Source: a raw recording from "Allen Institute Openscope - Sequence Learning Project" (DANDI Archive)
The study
Head-fixed mice on a running wheel watch three 2 s natural movie clips (A, B, C) while two-photon imaging covers four visual cortical areas at two depths each. Random-order sessions precede and follow training on A-B-C. The collection was made to ask whether cortical neurons come to predict a learned sequence, and whether this is common to several areas.

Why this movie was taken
It is one random-order recording, with no earlier training on record, not chosen for its content. Awake mouse 688425 (female, 142 days, Cux2-CreERT2;Camk2a-tTA;Ai93 GCaMP6f), lateromedial visual cortex (LM), 175 µm deep, 63 min into the session. GCaMP6f in upper-layer excitatory neurons brightens when a cell fires. Left: fluorescence. Right: dF/F against each pixel's clip median, 0 to +58%; flickering speckle is noise. 142 frames, 0 to 59.32 s, about 0.42 s apart, each averaging 4 raw frames; 1.18 µm per pixel. Motion-corrected, cropped, smoothed; no bleaching correction. Grey (blank screen) starts at 4.8, 8.8, 14.9, 18.9, 26.9, 30.9 and 48.9 s, and is on at 0 s; clips fill the rest. Running (3 s means) is up to 15 cm/s before 24 s, then 0 until 57 s, then 5.

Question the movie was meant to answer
Which cells, if any, change brightness, when, and is this related to clips, grey screen or running?

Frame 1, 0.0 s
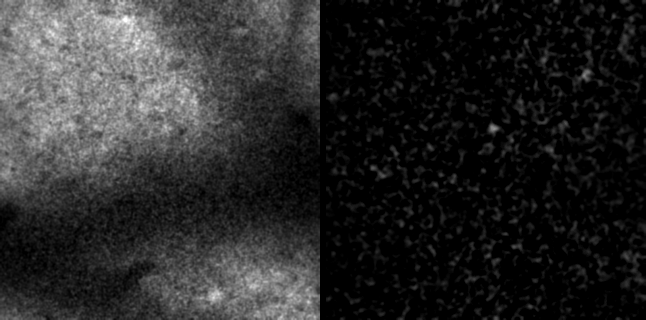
Layer 2/3 excitatory neurons of lateromedial cortex, a higher visual area, are being filmed in an awake mouse. They receive input from primary visual cortex and from each other, along with feedback and neuromodulatory signals that vary with arousal and running. When such a cell fires, calcium enters and GCaMP6f brightens within a fraction of a second, then fades over roughly a second, so each frame sums recent spiking. The recording tests whether particular cells respond to clips, to grey screen or to running; with no earlier training on record, it can serve as a baseline for learned prediction.

Most of the population is quiet now, during grey screen and with running averaging zero over the first 3 s. The labelled tissue shows diffuse fluorescence, probably from densely packed dendrites and axons, with small dark gaps that may be nuclei or unlabelled structures. The broad dark band between the two brighter regions is probably the shadow of an overlying blood vessel, so low signal there need not mean silent cells. In dF/F, one compact, roughly soma-sized spot near the edge of the larger bright region stands above the speckle, with a fainter ring beside it. The spot is possibly one active neuron, but a single frame cannot establish that.

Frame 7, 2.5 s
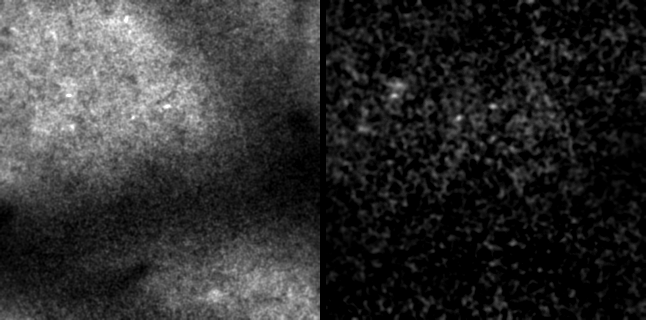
One neuron, or a stretch of its dendrite, has probably fired a brief burst within the larger bright region, about 1 s into clip A (shown from 0.8 s): calcium rises sharply at 1.7 s in an elongated, tapering structure, peaks by 2.1 s and is already fading at 2.5 s. A thin neurite below it brightens at the same two times, possibly part of the same cell. This fits a visual response, but one occurrence cannot separate it from spontaneous firing. Running averages zero over these seconds, so locomotion is an unlikely driver.

The spot noted at 0 s persists at 0.4 s and fades after 0.8 s, supporting a real, decaying transient in one cell. Neuropil across the larger region climbs from 1.7 s and is almost 5% up by 2.5 s, with several new puncta, while the smaller region does not follow. This is probably distributed synaptic and dendritic activity in the larger region rather than a change affecting the whole field.

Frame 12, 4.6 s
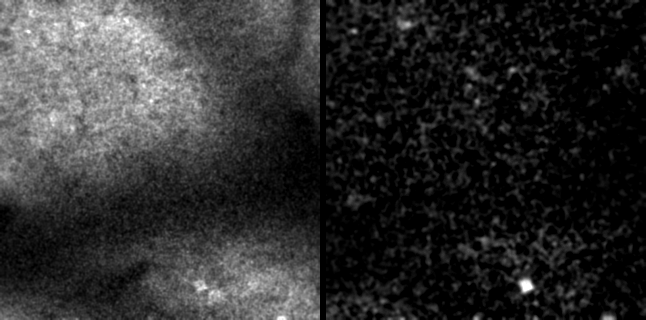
Small, changing sets of LM neurons fire in turn while most of the population stays quiet. At 2.9 s three separate compact sources, probably cell bodies, brighten together: two in the larger bright region and one in the vessel-shadowed margin beside it. All dim by 3.4 s and are lost in the noise by 3.8 s, consistent with brief bursts and GCaMP6f decay. A different cell flashes at 4.2 s, leaving only a faint trace at 4.6 s, when one in the smaller bright region and another at the field edge fire, and the neuropil there also brightens modestly from 4.2 s.

Clip A gives way to clip B at 2.8 s. The three cells may share a response to that switch, but one of them was already rising in the 2.5 s frame, and the neuropil of the larger region had been climbing since 1.7 s before peaking about 6% up at 2.9 s. Late features of clip A or shared network input are therefore as likely. The later flashes, 1.4 to 1.8 s into B, precede grey onset, so they are not responses to grey; clip features or spontaneous firing could explain them.

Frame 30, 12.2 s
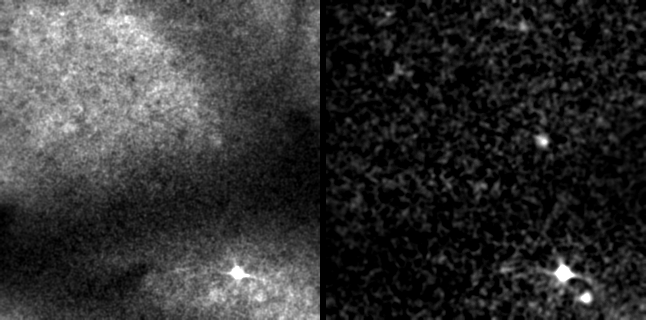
LM activity alternates with the stimulus: some cells take the grey periods and others take the clips. A soma in the larger bright region reaches the top of the dF/F range at 5.0 s, just after grey onset, holds to 5.9 s, and fires again at 9.3 s, about half a second into the next grey, but not during clip C between them. It may respond to clip offset or to the blank screen. Later in grey a second group joins: at least three sources around the margins are lit at 6.3 to 6.7 s and again at 10.1 s, each over a second into grey.

About seven sources are active at 7.2 s, 0.4 s into clip C, but three are carried over from that grey group, so only the rest can be onset responses. At 8.0 s, 1.2 s into C, two somata in the larger region, one strong and one weak, and a cell at the field edge brighten. The mouse is running for part of this period, so arousal may amplify these signals.

By 12.2 s, 1.3 s into clip B, a neuron in the smaller bright region fires strongly enough to reveal calcium in its thin processes, probably dendrites, while neuropil there rises about 9%.

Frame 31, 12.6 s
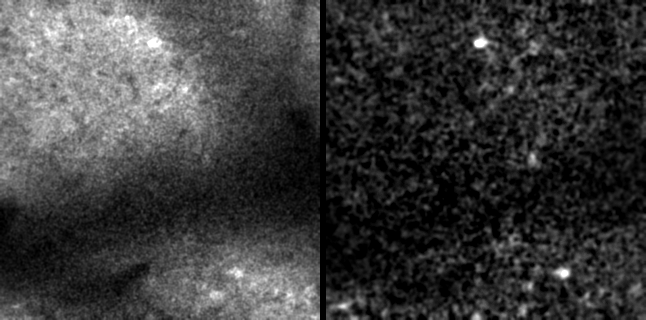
Shared LM activity surges late in clip B: neuropil climbs to its highest level so far in both regions, about 8% above its usual level in the larger and 11% in the smaller, so many processes are active at once. Against this rise, a neuron at the edge of the larger region jumps from background to strong dF/F, implying a burst since 12.2 s. A cell at the field edge in the smaller region lights as well, 1.7 s into B, close to the moment at which it lit in the previous B (4.6 s), a first hint that it follows that clip. All this precedes the switch to clip A at 12.9 s, so it is not a response to the switch; late clip features, arousal or spontaneous firing could each explain it.

The strongly active neuron in the smaller region is dimmer and its processes are lost in the noise, consistent with firing having slowed as calcium clears. Its neighbour and a cell in the shadowed margin have faded too. A fainter source near that margin cell is probably a separate cell or dendrite, because the fading neuron has not shifted with it.

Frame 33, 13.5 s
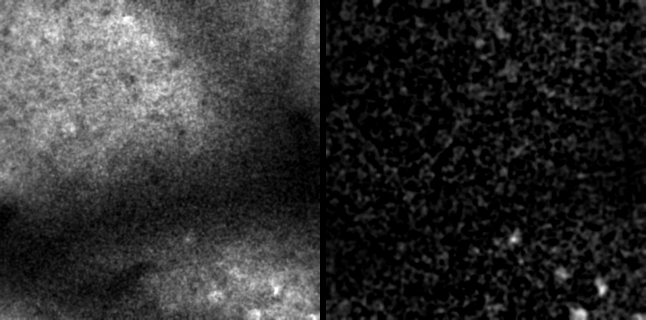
The shared surge subsides as clip B gives way to clip A at 12.9 s, and compact activity narrows to the smaller bright region. Neuropil falls from about 8% to 1% above its usual level in the larger region and from 11% to 4% in the smaller by 13.5 s. The neuron at the edge of the larger region stays strongly active through 13.0 s, so its calcium transient spans the switch, then falls nearly to background. A cell cut off by the field edge rises sharply at 13.0 s and is fading at 13.5 s, suggesting a brief burst close to the switch, although its onset cannot be placed securely before or after it.

A neighbour of that cell has been climbing since 12.6 s and is brightest at 13.5 s, so it began before clip A; a source in the shadowed margin appears by 13.5 s, about 0.6 s into A. The falling neuropil argues against a general arousal signal at this moment. The neuron seen with its processes at 12.2 s drops steeply by 13.0 s and is slightly brighter at 13.5 s, which may be a few renewed spikes.

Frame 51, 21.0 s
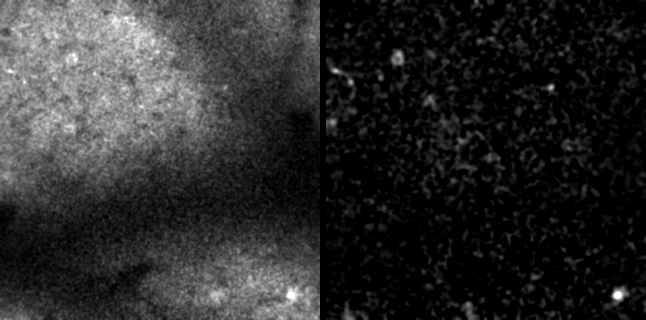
Individual LM neurons now repeat their behaviour with the stimulus. The larger-region soma that followed the grey onsets at 4.8 and 8.8 s fires again at 14.7 to 15.1 s and at 18.9 to 19.8 s, beginning at about the grey onsets of 14.9 and 18.9 s. It has therefore fired at all four grey onsets so far and at little else, which suggests a response to clip offset or blank screen. The two larger-region somata that brightened in clip C at 8.0 s peak together again at 17.7 to 18.1 s, 0.8 to 1.2 s into the next C, having been silent in B and A between. In V1, repeated movies evoke similarly brief, precisely timed episodes in single cells (PMC8397750). As C ends, at 18.5 to 18.9 s, two smaller-region neurons are strongly active; one also lit at the end of the previous C.

Neuropil tracks the alternation. It sinks in grey, to about 6% below its usual level at 16.8 s and 5% below at 19.8 s, and rises through C, so grey probably withdraws shared synaptic input. At 21.0 s, too early in clip B to call evoked, a different neuron in the smaller region and a thin neurite at the field edge are bright.

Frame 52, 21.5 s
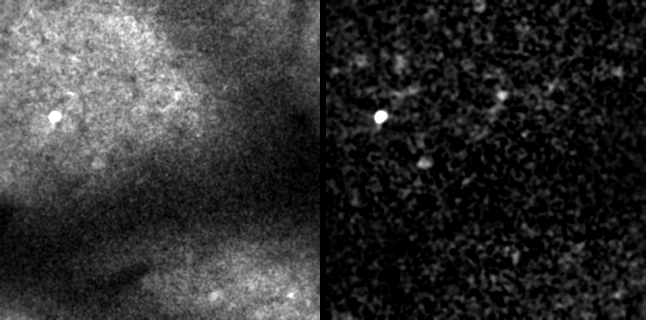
Clip B, begun at 20.9 s, brings LM's shared activity back up, and one neuron in the larger bright region fires strongly. Neuropil rises in both regions between 21.0 and 21.5 s, by about 3% in the larger and 7% in the smaller, after having been depressed in grey. The neuron's calcium signal goes from background to the top of the dF/F range, implying a burst of spikes, and a short stub beneath the soma is probably a proximal dendrite filling with calcium. Two other sources in this region brighten more weakly. The timing, about 0.6 s into the clip, fits a sparse visual response, though the mouse is also running faster now.

The active cell in the smaller region falls to about half and the edge neurite fades, as does the punctum last seen at 21.0 s. GCaMP6f can decay this quickly after a brief burst. The surrounding tissue texture does not change, so cells moving in and out of focus are unlikely to account for the exchange.

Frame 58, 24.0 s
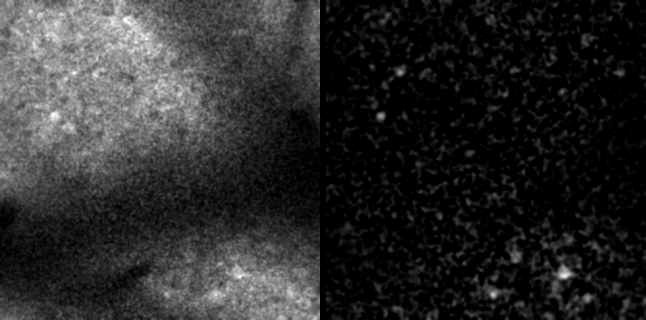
One LM neuron fires at the same moment of two successive presentations of clip B. The strongly bright cell in the larger region stays high through 21.9 s, fades at 22.3 s, is undetectable at 22.7 and 23.1 s, then returns to the top of the dF/F range at 23.6 s. Clip B began at 20.9 and again at 22.9 s, so the cell peaks about 0.6 s into each, as expected if a particular feature of the clip drives it. The preference is not firm: it was silent in the B shown from 10.9 s and fired later, 1.4 s in, during the first B.

Two neighbours peak in between, at 22.3 and 23.1 s, and the field-edge cell that lit late in earlier B clips lights again at 22.7 s. By 24.0 s the first cell is faint, and several sources in the smaller region are active, including the neuron whose processes were visible at 12.2 s, late in another B. The mouse runs fastest in these seconds, but dark gaps and tissue texture stay the same while the cell is bright and while it is dark, so movement of the focal plane is an unlikely cause.

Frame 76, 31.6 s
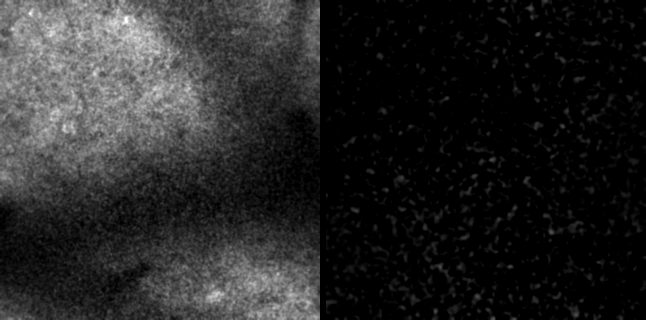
LM becomes much quieter once running stops at 24 s, but clip-related firing does not end at once. The smaller-region neuron with visible processes is active at 24.0 to 24.4 s and again, at the top of the range, at 26.1 to 26.5 s, in each case 1.1 to 1.6 s into clip B, as at 12.2 s. The field-edge cell of that region lights at 24.8 s, as it has near the end of each earlier B. A cell at the margin of the larger region is active at 25.2 s. Firing without running is therefore possible.

All are silent by 27 s, and few sources are strongly active until the end of this interval. The grey onsets at 26.9 and 30.9 s no longer recruit the soma that fired at all four grey onsets before 24 s, so that response may depend on running or arousal, or may have adapted. Neuropil sinks about 6% below its usual level in the first of these greys and 5% in the second; between them, in clip A, it stays near its usual level, which supports visual drive without running. A field-edge process lights at 29.4 to 29.9 s. A ring-like cell and a bright soma stay visible without dF/F, so their brightness reflects steady indicator level.

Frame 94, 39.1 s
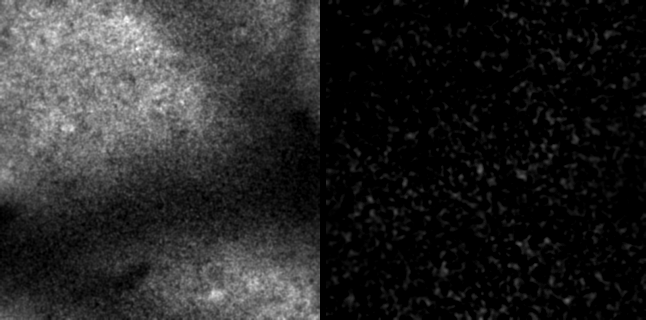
LM stays sparsely active without running, and both its cells and its shared signal depend on which clip is shown. Clips A, C and A run from 32.9 s, then B from 38.9 s. Neuropil in the larger region rises about 3% at 33.7 to 34.1 s and 2% at 37.9 s, each roughly 1 s into A, but lies below its usual level through most of C and near the grey level at 39.1 s.

Single cells repeat with it. The elongated structure active in the first clip A lights at 34.1 s, again 1.2 s in. A source in the larger region is active at 33.2 and 37.0 s, just after each A begins, and one at the field edge at 37.4 to 37.9 s. In C, one of the two larger-region somata that fired at 8.0 and 18.1 s fires at 35.8 s, 0.9 s in, and the smaller-region neuron that fired as earlier C clips ended lights at 36.6 s. A source in the shadowed margin is lit at 32.8 s, still in grey. Such clip-locked firing evidently does not require running, although fewer cells take part than before 24 s.

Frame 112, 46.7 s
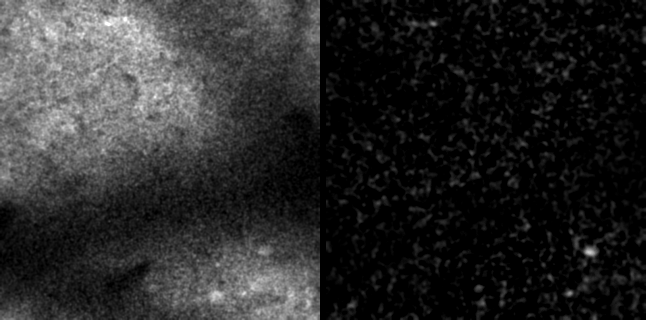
Three presentations of clip C in a row, from 40.9 s, let LM neurons repeat themselves while the mouse stays still. The two larger-region C somata are weak in the first (the second soma at 42.1 s), one alone is weakly active in the second (43.8 s), and both fire clearly at 45.9 s, 1 s into the third. The smaller-region neuron that fires as C ends is strong at 44.6 to 45.0 s, at the end of the second, and fires again at 46.7 s, at the end of the third. Timing within the clip is therefore kept while response size varies, as described for V1 movie responses (PMC8397750).

Other activity is less regular. The field-edge cell that lights late in B does so at 40.8 s. A source cut off by the field edge is active at 40.4 s, a compact cell in the shadowed margin at 41.7 s and another at the opposite edge at 42.9 s. Neuropil is raised by 2 to 4% during the first C, from 41.7 to 42.5 s, but is low in the next two, so shared input does not simply follow the clip.

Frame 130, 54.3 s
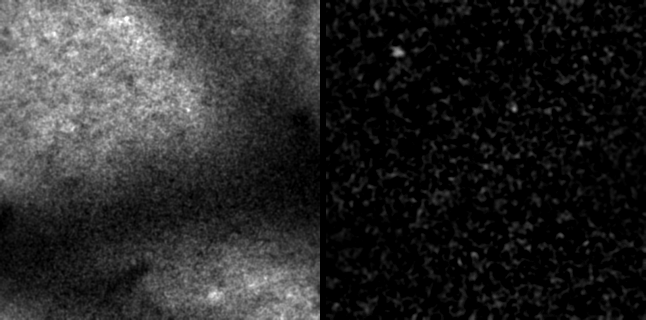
Clip-locked firing continues in LM without running. A soma at the shadowed margin of the larger region is already intensely active at 48.8 s, about when grey begins, and stays bright at 49.2 s, so it is too early to be called an offset response. The soma that fired at every grey onset while the mouse ran returns only weakly at 49.2 s, and a source across the vessel shadow that was lit in the earlier greys brightens until 50.1 s. By 50.5 s only faint sources remain.

Clip A from 50.9 s then recruits cells in an order seen in the A from 36.9 s: a field-edge cell at 51.3 s, another edge cell at 51.7 s, and the elongated structure of the larger region at 52.2 s. Neuropil in the larger region is up 2 to 3% from 51.7 to 52.6 s and falls by 53.0 s as clip C starts. In C the two larger-region somata that prefer it fire together again at 53.9 s, 1 s in, and the stronger is still bright at 54.3 s, when the diffuse rise is absent. The neuropil rise about 1 s into a clip thus belongs mainly to A.

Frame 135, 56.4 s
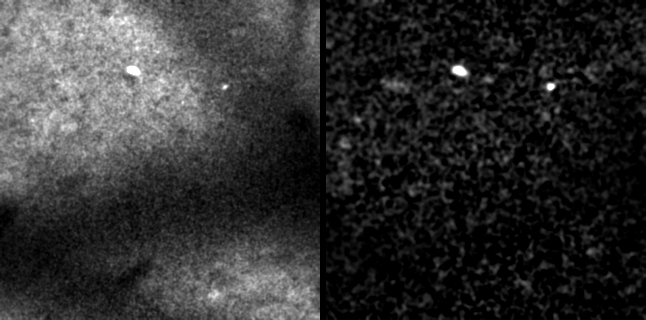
LM replays clip-specific firing with the mouse still recorded as not running. As clip C ends, at 54.7 s, the smaller-region neuron that fires at the close of C lights again with two others: a stronger one in the same region and a larger-region neuron whose signal forms a ring, consistent with cytoplasmic GCaMP6f around a dark nucleus. All are lost by 55.1 s. Clip A from 54.9 s then recruits its own cells in the order seen from 50.9 s: a field-edge cell with a source in the larger region at 55.1 s, another edge cell at 55.5 s, and the elongated structure at 56.0 s.

Neuropil in the larger region rises from 56.0 s to about 5% above its usual level at 56.4 s, as in earlier A clips. At 56.4 s the ring-like neuron jumps to the top of the dF/F range as a filled spot, with a compact source in the shadowed margin. It has now fired late in a C and late in an A, so it does not share the strict preference of the other cells. More sources are active than in most of the still period, so arousal may be building before the running reported after 57 s.

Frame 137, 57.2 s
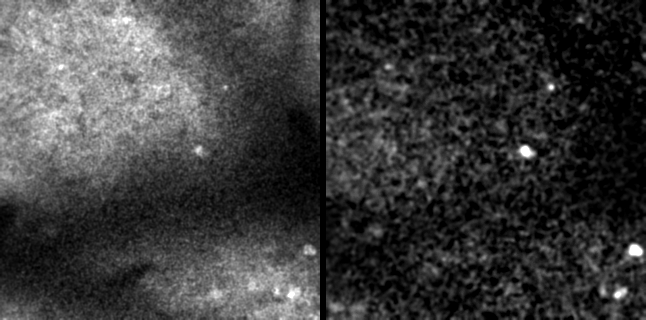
A broad LM surge accompanies the return of running. At 57.2 s, 0.3 s into clip C, neuropil jumps to about 9 to 10% above its usual level in both regions, matching the surge at 12.6 s, and one cell at the vessel-side margin of the larger region and two in the smaller region near the field edge go from background to high dF/F, most to the top of the range. None of the seven earlier C onsets brought such a jump, so the clip alone is an unlikely cause; running-related arousal, perhaps adding to visual input, fits better, although running speed is known here only as a 3 s mean. In other work, the sign of the link between running and activity differs among mouse visual areas (PMC8967903), so a rise in LM could not be assumed.

The strongly active soma of 56.4 s is nearly gone by 56.8 s, when neuropil in the larger region has eased to about 2%. The compact source in the shadowed margin stays bright then and is fading by 57.2 s, probably a separate, longer firing episode.

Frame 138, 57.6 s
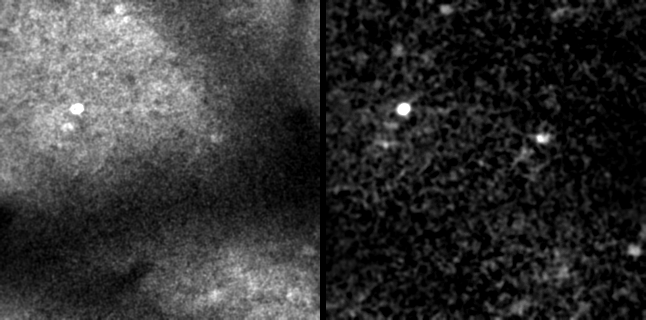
A neuron in the larger bright region that prefers clip C is now strongly active, about 0.7 s into that clip. Its compact soma jumps from background to the top of the dF/F range; it has fired 0.7 to 1.6 s into almost every earlier C, with and without running, so the clip is its most likely driver. Its companion C soma is only beginning to brighten.

The margin cell active at 57.2 s drops from the top of the range to a faint oblique trace, perhaps a dendrite, as a separate source appears beside it. In the smaller region, one edge cell dims in place and its neighbour disappears. The surge is easing but not over: neuropil is still raised about 5% in the larger region and 7% in the smaller, so the shared drive outlasts the cells it first accompanied. The rapid exchange is steep for GCaMP6f but possible after very brief bursts. The tissue texture and a steadily visible soma beneath the new cell are as before, so a change of focal plane need not be involved.

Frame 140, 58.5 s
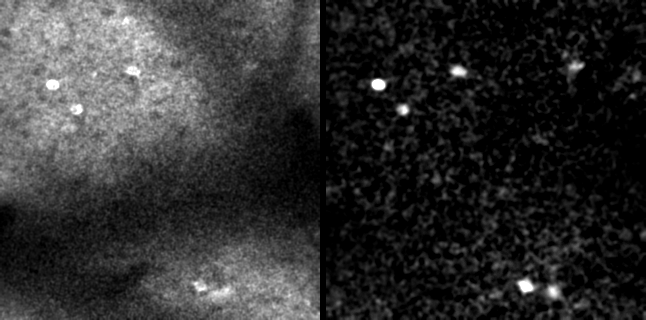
LM cells change places within clip C in their usual order. The neuron strongly active at 57.6 s holds its calcium through 58.1 s, and its companion C soma peaks at 58.1 s, 1.2 s in, having brightened at about this moment in all eight C clips, though weakly in some. By 58.5 s the first dims in place and the second is gone, consistent with firing that lasted several hundred milliseconds.

By 58.5 s, 1.6 s into C, two other larger-region somata have jumped from background, one of them the neuron active late in the C and A clips before, and so has a smaller-region neuron that also fired near the end of earlier C clips. A neighbour there was already rising at 58.1 s, so recruitment is staggered. These signals precede the switch at 58.9 s and are not responses to it. Diffuse activity has settled to about 2% in the larger region but remains 6% up in the smaller. About six sources are strongly active, against fewer than one in a typical still frame, so running-related arousal probably adds to the clip's drive; very slight tissue displacement during running may exaggerate some changes.

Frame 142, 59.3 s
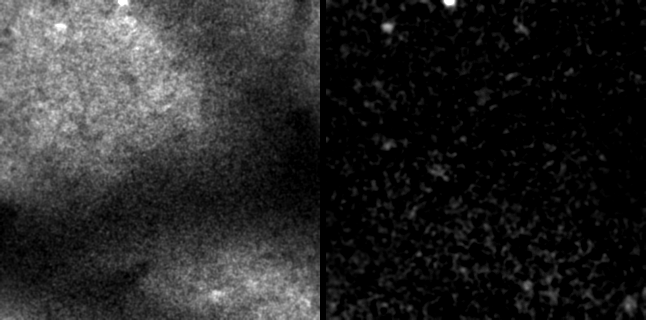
LM ends the movie with a last brief burst at the close of clip C, then a fall back to quiet. At 58.9 s neuropil in the larger region rises again to about 6% and six sources are strongly active: new ones at the field edge, inside the larger region and at its vessel-side margin, with two in the smaller region. The three larger-region somata from 58.5 s are fading or gone. The new signals appear too close to the switch to be called evoked by clip B, which begins at 58.9 s.

By 59.3 s, about 0.4 s into B, only the field-edge neuron remains near the top of the range, another fades in place, and neuropil in the larger region is slightly below its usual level, though not as low as in grey. Running therefore does not hold shared activity up continuously. Across the minute, several cells nevertheless kept to one clip and one moment within it, with and without running, and one soma kept to grey onset mainly while the mouse ran.

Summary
In upper-layer LM, excitatory neurons combine visual, local and state-related input. Each fires briefly, calcium enters, and GCaMP6f brightens and decays. Activity was sparse and passed between cells, but much of the turnover followed the stimulus. Two somata in the larger bright region fired about 1 s into clip C, one in all eight presentations and the other in seven. A smaller-region neuron fired as C ended, in seven of eight. Clip A recruited two edge cells and an elongated structure in a repeating order, and a field-edge cell lit near the end of each full clip B. One soma fired at each of four grey onsets before 24 s, but weakly or not at all at three later ones. Neuropil averaged 3 to 4% lower in grey than in clips, and in the larger region rose most consistently about 1 s into A. Running went with more active cells: about 2.5 strongly active sources per frame before 24 s and after 57 s, against 0.6 between. Neuropil surged in both regions at 12.6 and 57.2 s, the second as running returned. Tissue texture stayed nearly constant, so focal shifts were small.

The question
Largely answered. Many cells brighten, and a minority do so with particular stimuli: 13 of 89 strongly brightening sources were stimulus-locked by a shuffle test that would pass fewer than one by chance, and scrambled stimulus orders gave none or one. Clip C cells fired at 8.0, 18.1, 35.8, 45.9, 53.9 and 57.6 to 58.1 s, clip A cells at 51.3 to 52.2 and 55.1 to 56.0 s, a late-B cell at 4.6, 12.6, 22.7, 24.8 and 40.8 s, and a grey-onset soma at 5.0, 9.3, 15.1 and 19.4 s. Clip locking did not require running. Running went with higher activity in both clips and grey, but there was only one long still period, so time in the recording and arousal cannot be separated from it. Response size varied between repeats, and many other cells fired once or irregularly.

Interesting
1. Clip A recruited cells in order, at about 0.3, 0.7 and 1.2 s, at 51.3 to 52.2 and 55.1 to 56.0 s, without recorded running. LM cells may mark successive moments of a clip, as V1 cells do for movies (PMC8397750). Moderate confidence: seven presentations, some weak. Test: repeat each clip many times and measure timing reliability, with eye position tracked.

2. One soma fired at four grey onsets before 24 s, then weakly or not at all at 26.9, 30.9 and 48.9 s, when the mouse was still. A response to offset or blank screen may be gated by running or arousal, or may have adapted. Low to moderate confidence: seven onsets and one change of state. Test: interleave grey with running and rest many times, with pupil size recorded.

3. A soma in the smaller region stays bright throughout, and a ring-like cell in the larger region is visible at 31.6 s, with little dF/F. They may carry more indicator or have high resting calcium. Their steady brightness is fairly certain, its cause is not. Test: add an activity-independent red label or image lifetime, and record their spikes electrically.

